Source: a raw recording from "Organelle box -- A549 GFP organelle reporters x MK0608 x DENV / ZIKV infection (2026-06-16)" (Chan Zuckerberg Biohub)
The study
Live A549 human lung adenocarcinoma cells carry one GFP organelle marker and one mCherry virus reporter. Wells are uninfected or infected with the virus matching the reporter, with MK-0608 (an inhibitor of viral genome replication) or DMSO, its solvent.

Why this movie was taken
It is one of 9 fields of well A6, the uninfected, DMSO-treated control for the Zika and MK-0608 wells; nobody chose it for what it shows. Top left: GFP-G3BP1, a stress granule marker (maximum projection, perhaps not the cells' whole depth). Top right: label-free phase, one plane, reconstructed from brightfield. Bottom left: mCherry pAL17, a ZIKV translocation sensor; from general knowledge, such sensors sit in the endoplasmic reticulum and move into the nucleus when cut by the viral protease. Bottom right: merge, GFP green, mCherry magenta. Spinning-disk confocal, 0.353 µm per pixel. Only 4 frames, at 0, 6, 12 and 18 h after the first, so cells can move, divide or detach unseen. Contrast is fixed, gamma 0.7; the brightest parts can saturate. Bleaching, drift and focus are uncorrected. Fields of one well may overlap and are not independent replicates.

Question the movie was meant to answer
Without virus or drug, how are G3BP1 and the sensor distributed, and does either, or the cells themselves, change over 18 h?

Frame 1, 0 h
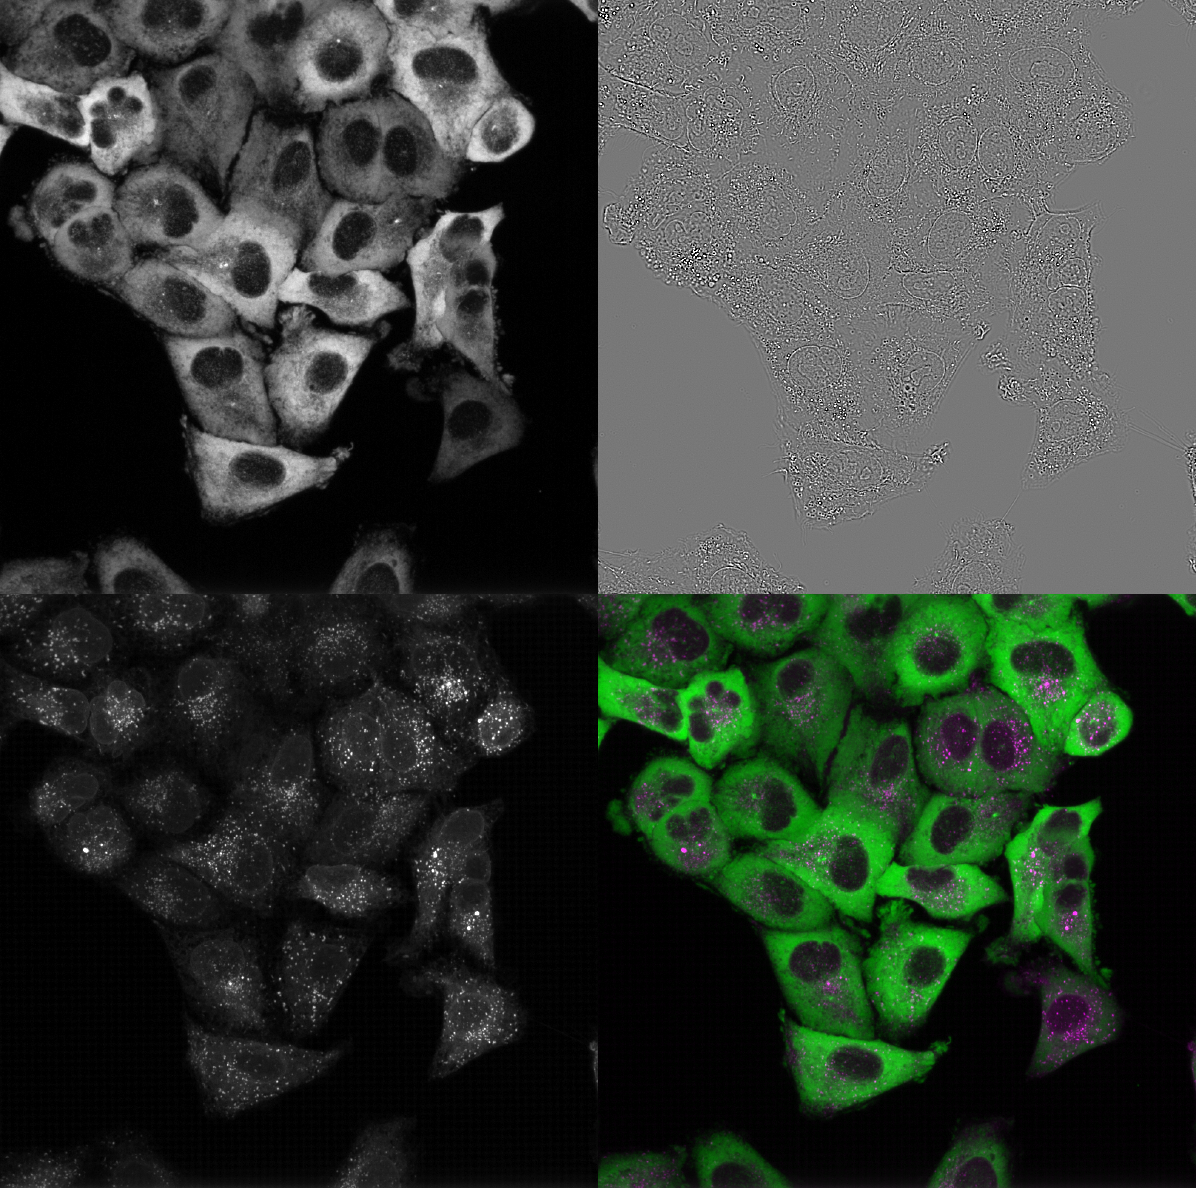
These A549 cells form a loose epithelial island with open substrate around it, and they carry two readouts of viral attack. G3BP1 is an RNA-binding protein that is normally dispersed in the cytosol. When translation initiation stalls and mRNAs leave polysomes, it condenses with them into stress granules. The Zika sensor is, from general knowledge, anchored in the endoplasmic reticulum until viral protease cuts it and a fragment enters the nucleus, as in a published flavivirus reporter of that design (PMC9640912). With neither virus nor drug, this well tests whether culture, solvent and imaging alone disturb either one.

At the start, the cells look largely unstressed: G3BP1 fills the cytoplasm smoothly and is excluded from nuclei. A few cells hold one or several small G3BP1 foci near the nucleus, too sparse to indicate a general stress-granule response. G3BP1 level varies severalfold between neighbours, probably reflecting unequal transgene expression.

The sensor gives a faint cytoplasmic haze, nuclear rims in some cells, and many bright perinuclear puncta. The puncta are probably lysosomes, where mCherry resists degradation, though aggregates are possible. Weak signal also lies over some nuclei, notably in a G3BP1-poor cell at the island's edge and in two adjoining G3BP1-poor nuclei, about twice the level of most other nuclei. A thin seam runs between those two nuclei, so they probably belong to two abutting cells, though one binucleate cell is possible. Their cytoplasm is sensor-rich too, which points to higher expression; without virus, this sets the assay's background. Several cells have lobed or multiple nuclei, perhaps from earlier faulty divisions in this cancer line or from deformed nuclear envelopes.

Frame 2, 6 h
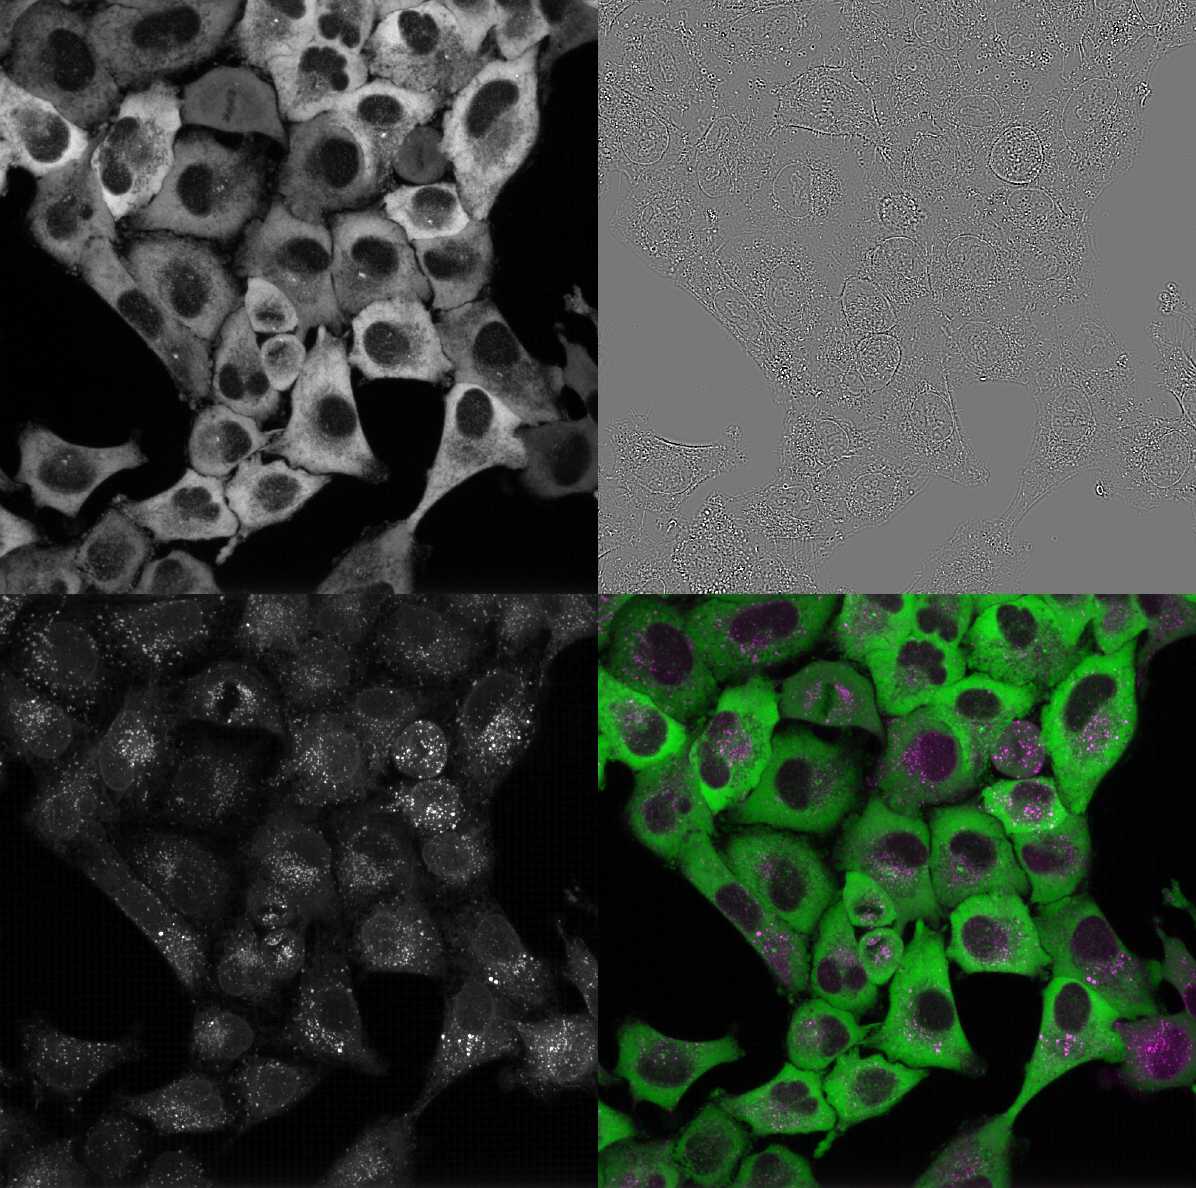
The culture is proliferating, and neither readout shows a broad stress or infection-like shift. Two cells are in metaphase. In one near the top of the island, the chromosomes form a narrow plate that excludes G3BP1, while G3BP1 spreads evenly through the rest of the cell, as expected once the nuclear envelope has broken down. Sensor puncta cluster on both sides of the plate, probably lysosomes gathered around the spindle poles. The other is a fully rounded, G3BP1-poor cell with a fainter but equally clear plate, again flanked by sensor puncta. It lies next to a G3BP1-poor interphase cell, near where the two G3BP1-poor nuclei sat at 0 h. If these are the same cells, those nuclei belonged to two cells rather than one binucleate cell. Two small, rounded neighbours at the island's centre, each with a compact, bar-shaped nucleus parallel to the other's, are probably daughters just finishing division.

More cells now occupy the field, and the open substrate has been partly filled: cells cover roughly 70% of it, up from just under 60%. Division and migration probably both contribute, though most individuals cannot be matched across 6 h.

G3BP1 remains diffuse in interphase cells, with only sparse foci. The sensor keeps its puncta and nuclear rims, and weak nuclear signal again marks a few G3BP1-poor cells, supporting a virus-independent background.

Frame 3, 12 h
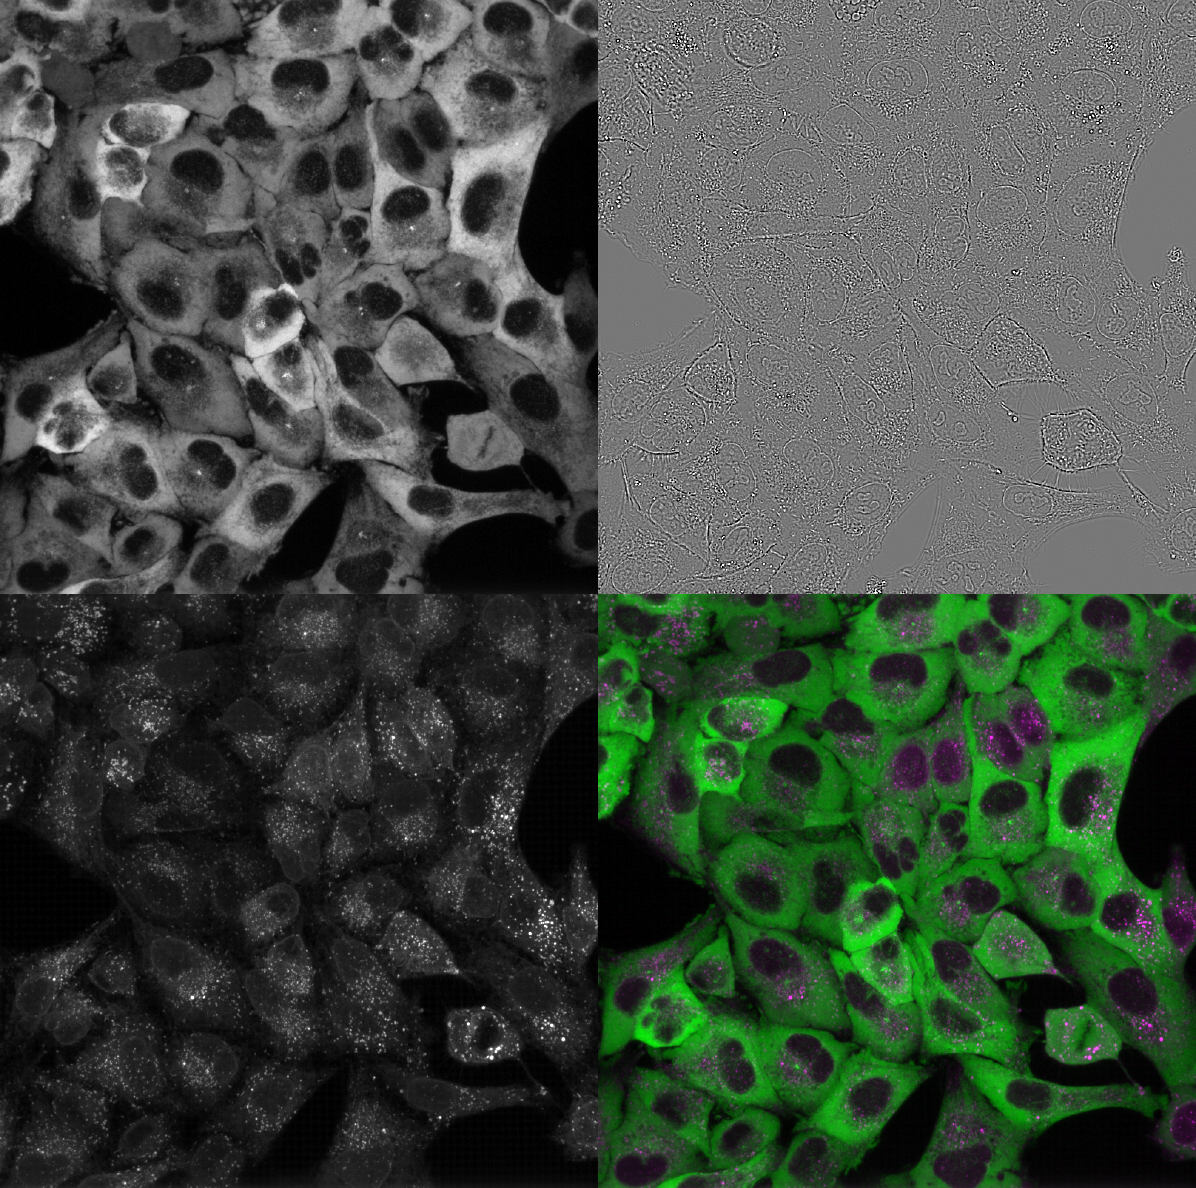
The culture keeps dividing and is closing into a nearly continuous sheet, still without a broad stress-granule response. A cell beside a remaining gap is in metaphase, with a G3BP1-excluding plate and sensor puncta on both sides. A neighbour with no clear nuclear exclusion of G3BP1 may be in early mitosis. Two more rounded, G3BP1-poor cells toward the upper left also lack nuclear exclusion and are probably mitotic, though neither shows a definite plate. The two post-mitotic cells at the island's centre probably persist as the adjacent G3BP1-bright pair, now larger and with interphase nuclei.

Two pairs of G3BP1-poor cells with nuclear sensor haze now lie where the G3BP1-poor interphase cell and the G3BP1-poor metaphase cell were at 6 h. They are probably the daughters of those two cells. The low-G3BP1, nuclear-haze state would then pass through division, as stable differences in transgene expression might. The haze is not just a merge effect of low G3BP1: sensor in these nuclei is about two to four times that of neighbouring nuclei. Their cytoplasm is also somewhat brighter, so most of the excess probably reflects more sensor per cell, although the nuclei exceed the cytoplasm by about 1.5-fold or more. In a cell without virus this is background, not evidence of cleavage. Elsewhere, G3BP1 foci stay few and sensor puncta remain perinuclear.

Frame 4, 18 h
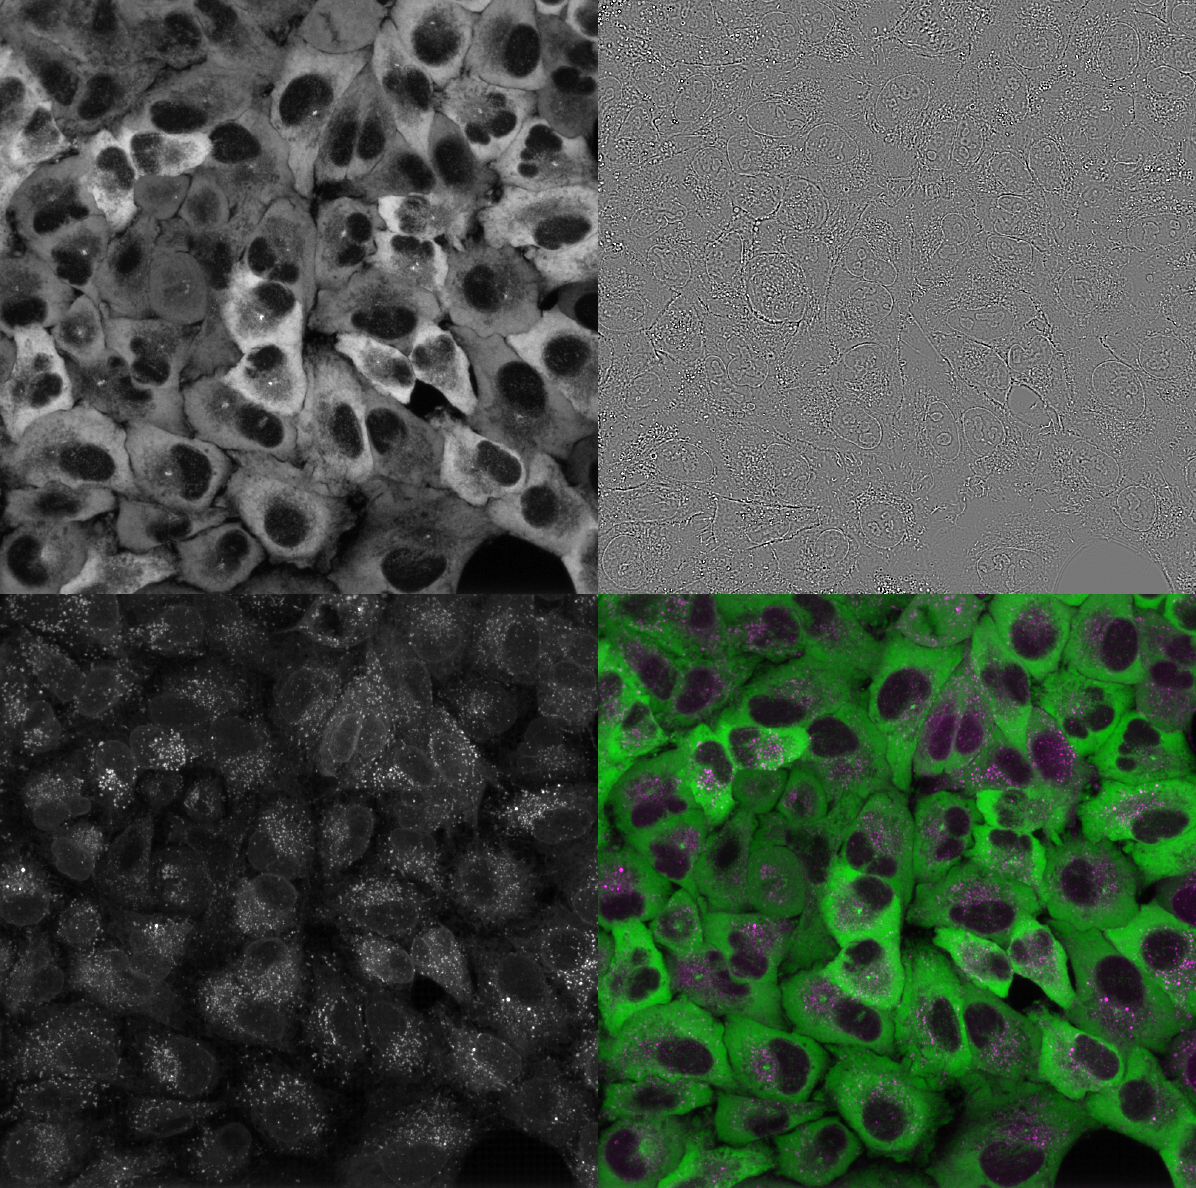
The culture is still proliferating and has closed into a nearly continuous sheet, with only small gaps left. A cell at the upper edge of the field is in clear metaphase: its chromosome plate excludes G3BP1, and sensor puncta lie around it. A new round cell left of the island's centre lacks clear nuclear exclusion of G3BP1, holds a faint bar-like dark zone, and is probably in mitosis too. The earlier metaphase cell and its possibly early-mitotic neighbour are gone. Two compact, G3BP1-bright cells now sit side by side at the remnant of their gap and are probably daughters of one of them, although 6 h is too long to assign parentage.

The two G3BP1-poor pairs persist with their nuclear sensor haze and no intensification. This favours a stable cell trait over progressive cleavage. The G3BP1-bright central pair also persists, each cell with a small perinuclear focus. Across the sheet, such foci remain one or a few per cell, no denser for the area covered than at 0 h, and G3BP1 otherwise stays diffuse.

Sensor puncta remain perinuclear, and typical nuclei still hold slightly less sensor than the cytoplasm around them. Without virus or drug, then, growth and crowding are the main changes over 18 h, with no widespread stress granules or sensor translocation at the four sampled times.

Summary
These A549 cells carry a stress readout, G3BP1, which condenses with stalled mRNAs into stress granules, and a Zika protease sensor, expected to leave the endoplasmic reticulum for the nucleus when cut. At 0 h the cells form a loose island with diffuse cytoplasmic G3BP1, sparse foci, and sensor in nuclear rims, haze and perinuclear puncta. At 6 h two cells are in metaphase, their chromosome plates excluding G3BP1, and two small, rounded cells at the island's centre are probably finishing division. At 12 h another metaphase cell sits beside a gap in a nearly continuous sheet, and a few other cells are probably mitotic. By 18 h the sheet is almost closed, a further cell at the field's upper edge is in metaphase, another round cell is probably mitotic, and two compact cells beside the remnant gap are probably recent daughters. Cells cover just under 60% of the field at first and more than 90% at the end. Division contributes, and cells spreading or migrating into the field probably do too. Neither readout shifts broadly.

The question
The movie answers this clearly for where the markers lie, but only partly for change. In all four frames G3BP1 is diffuse and excluded from interphase nuclei, with at most a few foci per cell, and it spreads through the metaphase cells at 6, 12 and 18 h. Foci per area of cells stay flat. The sensor stays mainly in perinuclear puncta, haze and nuclear rims, with a typical nuclear-to-cytoplasmic ratio of about 0.8 to 0.9 throughout and weak nuclear signal in a minority of cells from 0 h on. Two other fields of this well behave alike. In a Zika-infected field from another well, by contrast, sensor fills most nuclei by 12 h, the typical ratio passes 2, and G3BP1 foci rise several-fold, so both readouts can report a response here and did not. The main change is growth and crowding. Stress granules can form and dissolve within 6 h, so brief episodes could be missed. Small intensity changes could reflect bleaching or focus. One well cannot separate DMSO effects from ordinary culture.

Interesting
First, weak nuclear sensor signal recurs in some cells with little G3BP1, including two pairs at 12 and 18 h that probably descend from a G3BP1-poor interphase cell and a G3BP1-poor metaphase cell at 6 h. This suggests an inherited expression state. At 12 h the sensor in these nuclei is two to four times that of neighbours, so it is not a merge effect, but the cytoplasm is brighter too, and across all cells G3BP1 level predicts nuclear sensor poorly. Tracking lineages every 10 minutes and blotting for cleaved sensor would separate higher expression from leaky cleavage.

Second, some cells hold a single G3BP1 focus beside the nucleus, as in both central cells at 18 h. It could be a small granule, a centrosome-associated body or an aggregate; lysosomal signal is less likely as a general explanation, since foci overlap sensor puncta about as often as chance predicts. Co-staining for PABP, pericentrin and LAMP1, plus cycloheximide to dissolve true stress granules, would separate these.

Third, many cells have lobed or multiple nuclei in every frame. This is clearly visible, but its cause is uncertain: failed cytokinesis, chromosome missegregation or nuclear-envelope deformation. Frequent imaging with a DNA marker, compared with parental A549 cells, would show when it arises and whether the transgenes contribute.

